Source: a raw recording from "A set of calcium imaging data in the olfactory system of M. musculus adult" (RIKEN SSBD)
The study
Two-photon GCaMP imaging in living adult mice of olfactory sensory neurons and of mitral/tufted cell dendrites in olfactory bulb glomeruli, under controlled nasal airflow and odor presentation. Series vary airflow rate, odor, dilution, and periodic versus continuous airflow.

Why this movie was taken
It is one trial of many in that collection. It is labelled acetophenone 1:100 with continuous airflow in place of sniff pulses; the odor itself may be pulsed. Cell type (mitral/tufted dendrites), odor, dilution and airflow mode are inferred; the meaning of 'Gua' in the file name is not explained. GCaMP variant is not recorded. Both panels show the same 509 x 24 µm strip (0.66 µm per pixel, enlarged 3x). Top: fluorescence in gray, lightly smoothed. Bottom: dF/F against the mean of 47-52 s, blurred 4 µm: black no change, red +30%, yellow +80%, white +150% or more, blue -25%, cyan -50%. Frames are 0.106 s apart, each the mean of 3 scans, from 47.0 to 68.8 s of a 76 s recording. Stimulus times are not recorded; onset near 54 s is an estimate for the series. There is no motion or bleaching correction, so tissue shifts can alter dF/F, and the fixed scale can clip.

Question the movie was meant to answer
Does fluorescence along the strip change around odor presentation under continuous airflow, and if so where, when and in which direction?

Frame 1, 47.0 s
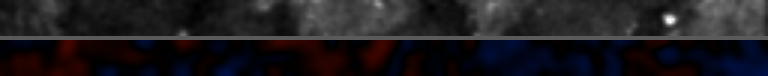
The strip crosses the glomerular layer of the olfactory bulb, where each glomerulus gathers the axons of sensory neurons that share one odorant receptor. These axons release glutamate onto the apical tufts of mitral and tufted cells, the inferred GCaMP-labelled population here. GCaMP brightens as calcium enters these dendrites through glutamate receptors and voltage-gated channels, so it reports excitation, shaped by inhibition from periglomerular and other local interneurons. Normally each sniff delivers odor in a pulse and drives input in step with breathing; nasal airflow can also excite sensory neurons mechanically. Continuous flow should remove much of that external rhythm, so the trial asks which glomeruli acetophenone excites or suppresses without it.

At present the dendrites appear to be quiet, well before the estimated odor onset. Brighter neuropil patches, one roughly 75 µm across near the middle, are probably glomerular tufts. The dimmer stretches between them may be gaps or glomeruli whose dendrites hold little calcium or indicator at rest. The compact bright spot in a dark gap toward one end may be a juxtaglomerular cell body or a dendrite cut across. The dF/F map shows only weak, mixed deviations: slightly above baseline in the central patch, slightly below in the next. One frame cannot separate spontaneous activity from noise or tissue movement.

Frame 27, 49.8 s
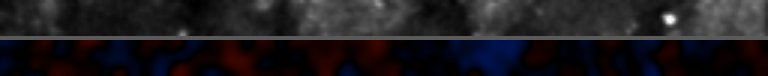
The dendrites are not strictly at rest: before the estimated odor onset, at least one glomerulus shows ongoing activity. From 47.1 to 47.6 s the tuft beside the large central glomerulus rose about 15-20% above baseline across its roughly 40-45 µm width, while the central tuft dipped to about -10%. Both were near baseline by 48.0 s; the smaller tuft dipped by about 10% from 48.5 to 49.0 s and is again slightly low now.

Because the rise fills one neuropil patch and stops at its borders, it probably reflects a shared dendritic burst. In other work, external tufted cells burst spontaneously and rhythmically (in mouse slices, PMC5776129), and gap junctions and glutamate spillover synchronize cells of one glomerulus. The central dip could reflect interglomerular inhibition or a different phase of residual breathing or airflow drive; one pairing cannot decide. The compact bright spot keeps its mean position, arguing against lateral drift, though not a focus shift. No sustained change has begun, so later odor responses must outlast or exceed these brief fluctuations.

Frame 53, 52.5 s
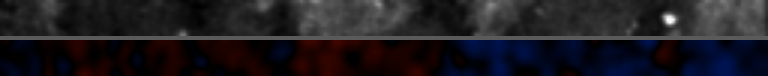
The smaller glomerulus beside the large central one fires a second brief burst, still before the estimated odor onset. Its tuft is about 10% low at 51.8-51.9 s, rises about 10-15% above baseline by 52.1 s, most strongly toward the margin away from the central glomerulus, and is slightly below baseline again at 52.5 s. The dendrites probably took up calcium during a short volley of spikes and synaptic input, then cleared it within half a second. Recurrence in the same tuft favors a local source, such as spontaneously bursting external tufted cells, though irregular sensory input to this glomerulus remains possible. The compact bright spot holds its mean position, so lateral drift is unlikely.

The central tuft stays near baseline during this burst, and its weak dip at 50.7 s accompanies only a slight rise next door. That weakens the case for interglomerular inhibition. The faint, opposite deviations across the strip at 52.5 s are within the earlier flicker, so no sustained response has begun.

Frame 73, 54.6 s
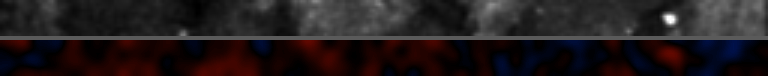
The large central glomerulus now fires brief bursts of its own, so spontaneous-looking activity is not confined to its smaller neighbour. Its tuft rises about 13% at 53.1 s, strongest at the margin away from that neighbour, about 20% and more evenly at 53.8-53.9 s, and about 10% at 54.5 s, returning to or below baseline between them. The smaller tuft rises about 10% at 53.1 s, dips at 53.6-53.7 s, then reaches about 15% at 54.3 s and has recovered by 54.6 s.

Each tuft probably pools calcium entry from many dendrites driven together. The two share one rise but otherwise keep separate timing, and the smaller tuft's dip precedes the largest central burst, which gives no support to central activity suppressing it. Three or four unequal events per tuft cannot establish a rhythm.

The tissue itself sways by about 0.2 µm, 1.6 times a second, through these pre-odor seconds, probably with breathing or an airflow cycle. Neither tuft's bursts clearly follow that pace, so movement or mechanical drive alone does not explain them. Although the bursts straddle the estimated odor onset, none persists or clearly exceeds earlier activity, so an odor response is not yet evident.

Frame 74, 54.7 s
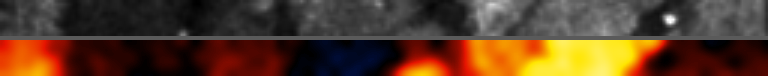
Several glomeruli are now strongly excited almost at once, the best candidate so far for the start of an odor response. Within about 0.1 s, the tuft beside the large central glomerulus rises to roughly 55% above baseline, and a broad stretch of dendritic neuropil next to it, about 75 µm long, rises to about 90-100%. That stretch was dim at rest but responds as a unit of glomerular size, so it probably holds at least one glomerulus.

A separate tuft at the far opposite end and a small patch beside the central glomerulus brighten too. The central tuft stays near or slightly below baseline, within its earlier flicker, so inhibition is not shown.

Such abrupt, selective recruitment probably reflects synchronous glutamate release from sensory axons whose receptors bind acetophenone, followed by dendritic calcium entry. The compact bright spot holds still, arguing against lateral movement. A shared mechanical or breathing-driven volley remains possible until persistence is seen.

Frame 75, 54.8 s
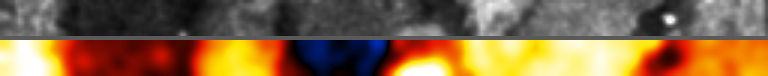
The odor response is probably spreading and growing, with the glomeruli joining in sequence. Within 0.1 s, the far-end tuft and the small patch beside the central glomerulus approach 150% above baseline, and the smaller tuft and its broad neighbour reach roughly 100-130%. Two tufts that had barely changed now follow: one across the central glomerulus from the smaller tuft rises to about 75-80%, and the one beyond the compact bright spot to about 55%.

These rises far exceed the earlier bursts. The stagger probably reflects receptors of different acetophenone sensitivity, so sensory axons reach effective glutamate release at different times; with high odor concentrations, many glomeruli are typically recruited.

The central tuft does not join. It averages only about 5% below baseline, still within its pre-odor flicker, so its receptor probably responds weakly if at all, and inhibition by its excited neighbours is not yet shown. The long dim stretch rises only about 15%. Such unequal changes argue against uniform brightening. Persistence is still untested.

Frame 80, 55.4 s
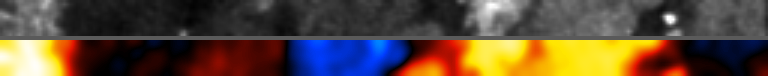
The odor-driven glomeruli now separate by how fast their excitation fades. The far-end tuft holds near 125-140% above baseline. The smaller tuft and its broad neighbour peaked at 54.8-54.9 s near 110% and 125% and have already slid to about 85-90%. The tuft beyond the bright spot falls much faster, from about 80% at 54.9-55.0 s to baseline by 55.4 s. The tuft across the central glomerulus falls from about 90% to 10%, and the small patch declines only partway. The long dim stretch also joins late, reaching about 40% at 55.0 s, and then recovers.

In the fast group, excitation probably ends as sensory input wanes or periglomerular and other interneurons curb the dendrites; stronger or longer input may outlast that inhibition elsewhere.

The central tuft edges just above baseline at 55.0-55.1 s, then drops to about -20%, well beyond its earlier dips. Delayed inhibition silencing its ongoing activity is the likeliest cause, though a local focus shift remains possible.

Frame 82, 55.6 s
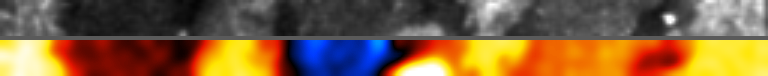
The glomeruli whose excitation had just collapsed fire a second volley, so their response repeats. In about 0.2 s, the tuft beyond the bright spot climbs from baseline to about 90%, the tuft across the central glomerulus from about 10% to nearly 80%, and the small patch from roughly 50-60% to about 150% at its core. These levels match the first peaks near 54.9 s, about 0.7 s earlier.

Their dendrites are probably re-excited by a shared drive, such as residual breathing, pulsed odor delivery or odor-evoked bursting. Before odor, the tissue swayed at a similar interval, which favors breathing or an airflow cycle, but two volleys cannot fix a period. The inhibition or waning input that ended the first volley was evidently short-lived.

The broad stretch beside the smaller tuft instead decays from about 85% to 55%, while the far-end tuft stays high. These opposing changes argue against a common movement artifact and suggest glomerulus-specific timing. The central tuft stays suppressed, near -20%, easing only slightly as the others rise, consistent with inhibition or lost ongoing drive.

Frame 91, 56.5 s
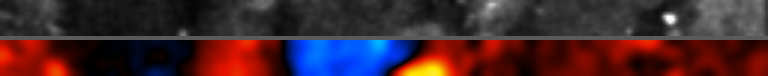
The repeating glomeruli end their second volley and fire a third, so the odor response now looks rhythmic. Just after 55.7 s, the tuft beyond the bright spot falls from about 90% to 10% and the tuft across the central glomerulus from about 85% to 15%. Both climb back to about 100% by 56.2 s, then fall again by 56.5 s. The spacing settles to about 0.6 s, the period of the tissue's pre-odor sway, so residual breathing or an airflow cycle probably gates sensory input, with inhibition perhaps sharpening each fall. That sway changed these tufts' fluorescence by less than 1% before odor, so movement alone cannot make the volleys. The long dim stretch rises to about 30% near 55.7 and 56.3 s, peaking late in each volley.

The smaller tuft and its broad neighbour instead decline almost steadily to about 10-15%, probably through receptor adaptation, transmitter depletion or accumulating inhibition. The far-end tuft also fades, with a partial rebound to about 85% at 56.1 s, and ends near 20%.

The central tuft stays suppressed, easing to about -10 to -15% at each peak and reaching nearly -30% in the troughs. Its inhibition may outlast much of its neighbours' excitation, with weak rhythmic drive still getting through.

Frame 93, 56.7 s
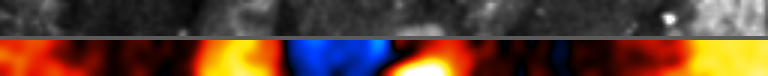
The repeating glomeruli start a fourth volley about 0.5 s after the third peaked, strengthening the case for a rhythmic odor response. The tuft beyond the bright spot leads, rising from about 10% to 45% at 56.6 s and 90% at 56.7 s. The tuft across the central glomerulus stays near 20-25% until 56.6 s, then jumps to about 75-80%, while the small patch again reaches about 150% at its core. This 0.1 s stagger argues against one rigid focus shift and suggests a shared drive, probably residual breathing, reaching threshold at different times. In the first volley the second tuft was ahead, so receptor sensitivity alone may not set the order.

The far-end tuft joins weakly, from about 20% to 35-40%, so it too probably receives rhythmic input. The smaller tuft and its broad neighbour instead sink toward baseline, consistent with adaptation or inhibition outlasting the drive. The central tuft remains suppressed, easing from about -30% to -20% as excitation rises elsewhere.

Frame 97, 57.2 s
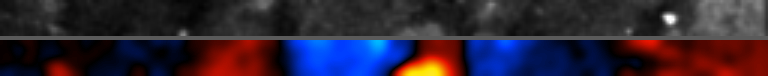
The repeating glomeruli complete their fourth volley as the smaller tuft and its broad neighbour pass from excitation into suppression. The tufts beyond the bright spot and across the central glomerulus peak near 100% at 56.8 s, about 0.6 s after the third peak, then fall to about 15%. The long dim stretch again fades slightly late, holding about 30% at 56.8-56.9 s. The far-end tuft returns to baseline, while the small patch still keeps more than half its peak signal.

The smaller tuft drops below baseline from 56.9 s and reaches about -17%; its broad neighbour is only about 5% below. Adaptation alone should end excitation without an undershoot unless it also removes ongoing drive, so accumulating local inhibition is a good candidate. The central tuft eases to about -7% at 56.8 s, then sinks to about -27%, supporting weak rhythmic drive superimposed on its suppression. The steady decline of the smaller and broad tufts through this volley marks a glomerulus-specific change rather than a shared focus shift.

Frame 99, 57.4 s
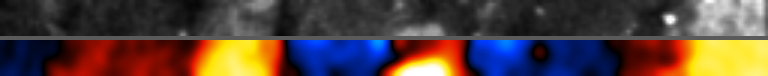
The repeating glomeruli fire a fifth volley, still about 0.6 s after the previous peak and with little loss of strength. The tuft beyond the bright spot climbs from about 15% to 60% and then 100% in 0.2 s. The tuft across the central glomerulus lags at about 30% before reaching about 90%, and the small patch returns to about 150% at its core. Their sensory axons probably still receive effective odor stimulation, gated by residual breathing or pulsed delivery, and recover enough between volleys to release glutamate again.

The far-end tuft no longer joins, slipping slightly below baseline, while the long dim stretch has begun its later rise, at about 15%. The smaller tuft stays near -20% and its broad neighbour near -8%. The central tuft eases clearly, from about -27% to -16%, so the rhythmic drive reaches it despite suppression. Because the volleys persist, fading odor alone does not explain the lost responses; glomerulus-specific inhibition or adaptation fits better. The suppressed smaller and broad tufts also make a strip-wide focus shift an unlikely cause of this volley.

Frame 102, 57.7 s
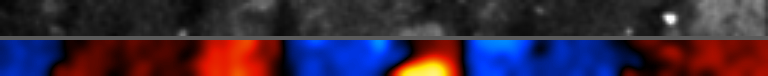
The repeating glomeruli finish their fifth volley, while the far-end tuft completes its change from strong excitation to suppression. The tuft beyond the bright spot and the one across the central glomerulus hold near 90-95% through 57.5 s, then fall to about 15-20% and 30% by 57.7 s. The small patch falls later and less. Calcium clearance, with falling input and perhaps feedback inhibition, probably ends the volley; the tissue's sway is too small in its effect on these tufts to explain so large a drop.

The long dim stretch peaks late again, at nearly 40% at 57.5 s. The central tuft eases to about -5% at the same moment and is back near -20% by 57.7 s, supporting a weak drive that still reaches its suppressed dendrites.

The far-end tuft shows no clear pulse, sinking to about -13%. Like the smaller tuft and its broad neighbour, which remain suppressed, it probably loses its ongoing activity to delayed inhibition, though sensory adaptation could add to this.

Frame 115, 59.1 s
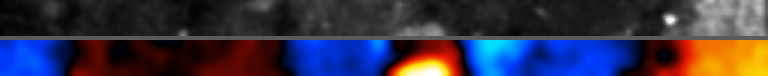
The repeating glomeruli fire their sixth and seventh volleys, peaking near 58.0 and 58.6 s, and start an eighth by 59.1 s, so the rhythmic response persists at about 0.6 s per cycle with little weakening. The tuft beyond the bright spot again leads: it reaches about 75% at 57.9 s and about 60% at 59.1 s while the tuft across the central glomerulus is still near 35-40% and 10%. The sensory axons probably receive a shared drive that brings each glomerulus to threshold at its own phase.

The central tuft now climbs from about -20 to -25% almost to baseline at 58.1 and 58.6 s, then sinks again between peaks. These pulses concentrate in particular processes, most strongly toward the margin away from the bright small patch, and peak with the late-responding dim stretch. That pattern suggests the tuft's own dendrites are driven through the suppression, rather than lit by its active neighbour.

The smaller tuft deepens to about -37% with at most a faint ripple, and its pre-odor bursts no longer appear. Silencing of spontaneous activity by inhibition fits best; the far-end tuft and broad neighbour lie near -20 to -25%.

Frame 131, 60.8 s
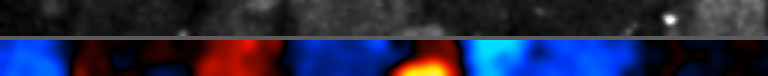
The repeating glomeruli complete their eighth volley (near 59.2-59.3 s) and fire two more (near 59.8 and 60.4 s), then reach a trough slightly deeper than before. The tuft beyond the bright spot peaks at about 95% at 60.4 s and falls to baseline by 60.8 s, just below its recent troughs of roughly 10-15%. The tuft across the central glomerulus still holds about 20%, and the small patch about half its peak. At 0.6 s per cycle the next rise is only just due, so the drive may be weakening, but one trough cannot show that it has stopped.

Before this, the long dim stretch strengthened to about 45% per volley from about 30% in the early ones, so it was being recruited more strongly, perhaps through weakening inhibition or slow facilitation.

The central tuft again nears baseline at each peak and falls to about -20% between. The smaller tuft (about -40%), its broad neighbour and the far-end tuft (about -25%) stay suppressed with only a 2-4% ripple, so their inhibition or lost drive has not yet lifted.

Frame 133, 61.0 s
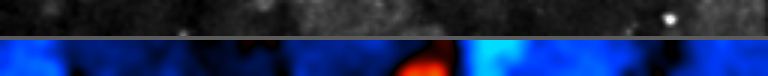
The repeating glomeruli miss their next volley, so the shared rhythmic drive has probably stopped or paused. At about 0.6 s per cycle they should be peaking near 61.0 s, yet the tuft beyond the bright spot keeps falling from baseline to about -22%. The tuft across the central glomerulus drops from about 20% to slightly below baseline, the long dim stretch slips to about -10%, and the small patch decays smoothly to less than half its level at 60.8 s. Their dendrites are probably clearing calcium with no new glutamate-driven entry. Odor offset explains this most simply, though a longer breath remains possible.

The undershoot beyond the bright spot suggests lingering inhibition or lost ongoing drive, now seen in a glomerulus that had been repeatedly excited. The central tuft stays near -13 to -18% instead of returning to baseline, as expected if its pulses share the missing drive. Because it does not darken as its neighbours fade, out-of-focus light remains a weak explanation for those pulses. The three strongly suppressed areas have not recovered.

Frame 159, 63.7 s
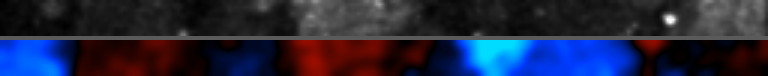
The odor-driven rhythm has ended, and the glomeruli now recover in different ways. No volley reappears over about 2.7 s, more than four former cycles, which makes odor offset much likelier than a single long breath. The small patch clears its remaining calcium to near baseline by about 61.6 s.

The central tuft escapes suppression, rising from about -18% at 60.9 s through baseline near 61.4 s to about +10% by 61.7 s, then fluctuating around +10-18%. This lasting, non-pulsing rise is probably a rebound as inhibition lifts and ongoing drive returns. Its pre-odor pattern of bright processes, blurred during the volleys, also returns, so a lasting focus shift is unlikely there. The tuft beyond the bright spot recovers to baseline over about 1 s, and the long dim stretch settles slightly above it. The tuft across the central glomerulus instead undershoots to about -15% before recovering.

The smaller tuft (about -40 to -50%), its broad neighbour and the far-end tuft (about -25 to -30%) stay suppressed. All three were strongly excited early, so adapted sensory axons or long-lasting inhibition may keep their ongoing drive low. Recovery alongside unchanged suppression argues against a uniform focus shift or bleaching.

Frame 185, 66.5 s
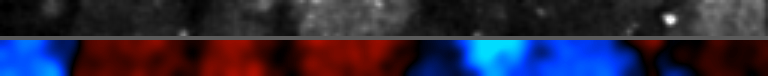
The tuft across the central glomerulus now moves from post-odor undershoot into a slow rebound, as the central tuft did earlier. Its dendrites start about 5% below baseline, cross it near 64.4 s and reach about +15-20% by 66.1-66.5 s, roughly 3 s behind the central tuft at the crossing. This gradual rise, without volleys, probably reflects inhibition lifting and tonic synaptic or intrinsic drive returning, rather than renewed odor input. Since this glomerulus was repeatedly excited by odor, rebound is not confined to purely suppressed ones; slow focus drift could still contribute to so small a change.

The central tuft stays raised, fluctuating around +10-20%, and the long dim stretch near +10%. The smaller tuft (about -40 to -50%), its broad neighbour and the far-end tuft (both about -25 to -30%) show no recovery more than 5 s after the last volley. Such duration outlasts typical fast GABA-A inhibition, making sensory adaptation, slow presynaptic inhibition or a lasting loss of dendritic spiking better candidates. In other mice, a 30 s odor left glomerular odor responses reduced for minutes while nerve-evoked responses were spared, pointing to adaptation in the sensory neurons (PMC4585128).

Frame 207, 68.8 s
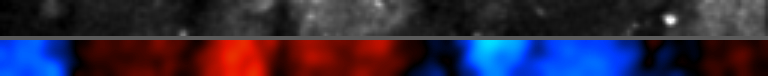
The recovered glomeruli fluctuate again with separate timing, as before odor, while the suppressed ones remain nearly silent. The central tuft falls from about +20% at 67.0 s to +5% at 67.3 and 67.6 s and regains nearly +20% by 68.4 s. The tuft across from it climbs to nearly +30% at 66.7 s, dips to about +18% at 67.7-68.1 s and ends near +30%. These unsynchronized changes, no larger than pre-odor bursts, probably reflect returning local dendritic and synaptic activity rather than another odor volley. They also argue against slow focus drift as the only cause of the rebound.

The tissue's 1.6 Hz sway has continued since the volleys stopped, yet the strongest repeaters no longer pulse; only the long dim stretch keeps a ripple of 1-2% near that pace, which movement might explain. The breathing or airflow cycle therefore probably needs odor in the nose to drive strong volleys.

The smaller tuft lifts only from about -42% to -37%, and its broad neighbour and the far-end tuft stay at -25 to -30% about 8 s after the last volley; clear bursts of the smaller tuft have not returned. Odor thus left glomerulus-specific aftereffects: elevated ongoing activity in some, lasting loss in others. Fluorescence alone cannot separate adapted sensory axons from prolonged inhibition.

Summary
Each glomerulus pools sensory axons sharing one odorant receptor. Their glutamate drives calcium into mitral/tufted dendrites (the inferred labelled cells), while local interneurons can restrain them. Before 54.6 s, the central glomerulus and its smaller neighbour fired brief, mostly separately timed bursts of 10-20%. From 54.7 s most glomeruli were excited within about 0.3 s, while the central tuft fell from 55.3 s, reaching nearly -30% by 56.5 s. Responses then diverged. The tufts beyond the compact bright spot and across the central glomerulus, with the small patch and more weakly the long dim stretch, fired ten volleys about 0.6 s apart until 60.4 s. The smaller tuft, its broad neighbour and the far-end tuft faded from their first peak and passed into suppression by about 57-58 s, probably through adaptation or inhibition. The rhythm stopped by 61.0 s. The central tuft rebounded to about +10-20% by 62.8 s, and the tuft across from it rose slowly to nearly +30%, while the three suppressed areas stayed at about -25 to -50% through 68.8 s.

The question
Partly answered. Fluorescence clearly changes around the estimated odor time: a fast rise at 54.7-54.8 s in most glomeruli, central suppression by 55.4 s, repeated rises such as 56.7 s, suppression of the smaller, broad, far-end and central tufts at 60.8 s, and mixed aftereffects at 68.8 s. The changes differ between neighbouring glomeruli and far exceed the earlier bursts, so bleaching or a uniform tissue shift cannot explain them, though local focus shifts may alter smaller values. Attribution to acetophenone rests on estimated timing; neither valve times nor a no-odor trial is available. With one trial and no comparison airflow mode, the effect of continuous airflow is untested, and the continuous label is itself inferred. Scale clipping hides the strongest peaks, and the uncorrected detector offset makes fractional changes too small, most of all in dim tufts, so percentages should not be ranked between glomeruli.

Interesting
1. The repeating glomeruli pulse at about 1.6 Hz under nominally continuous airflow, with volley times from the third onward steady to about 0.01 s in the leading tuft. The tissue sways at the same frequency before and after odor, while the strong volleys occur only during the response. This favors breathing or a residual airflow cycle gating odor input over an odor-evoked circuit rhythm; pulsed odor locked to that cycle remains possible. The sway changed the leading tuft's fluorescence by less than 1% before odor, so it does not itself make the volleys. Record respiration, nasal pressure and odor concentration, then change each independently.

2. Three strongly excited areas become suppressed while other glomeruli keep pulsing, and stay so about 8 s after the last volley. Sensory adaptation or slow presynaptic inhibition could silence ongoing drive. Adaptation in sensory neurons explains minutes-long habituation in mice (PMC4585128), but blocking the olfactory nerve barely changed spontaneous bulb firing in rats (PMC3166066), so lost sensory input may not be enough. The change is convincing, the mechanism uncertain, and focus drift could add to its depth. Image sensory axons and dendrites together, block GABA-B receptors, and track recovery for longer.

3. The central glomerulus is suppressed without clear prior excitation, pulses weakly in step with its neighbours, then rebounds. This suggests interglomerular inhibition over weak rhythmic input. The pulses recur in the same processes and are strongest away from the active small patch, so stray light from it is unlikely to explain them. I am moderately confident of the suppression and the pulses, less so of the inhibitory source. Repeat at several depths with a calcium-insensitive reference dye, and silence periglomerular or short-axon cells.

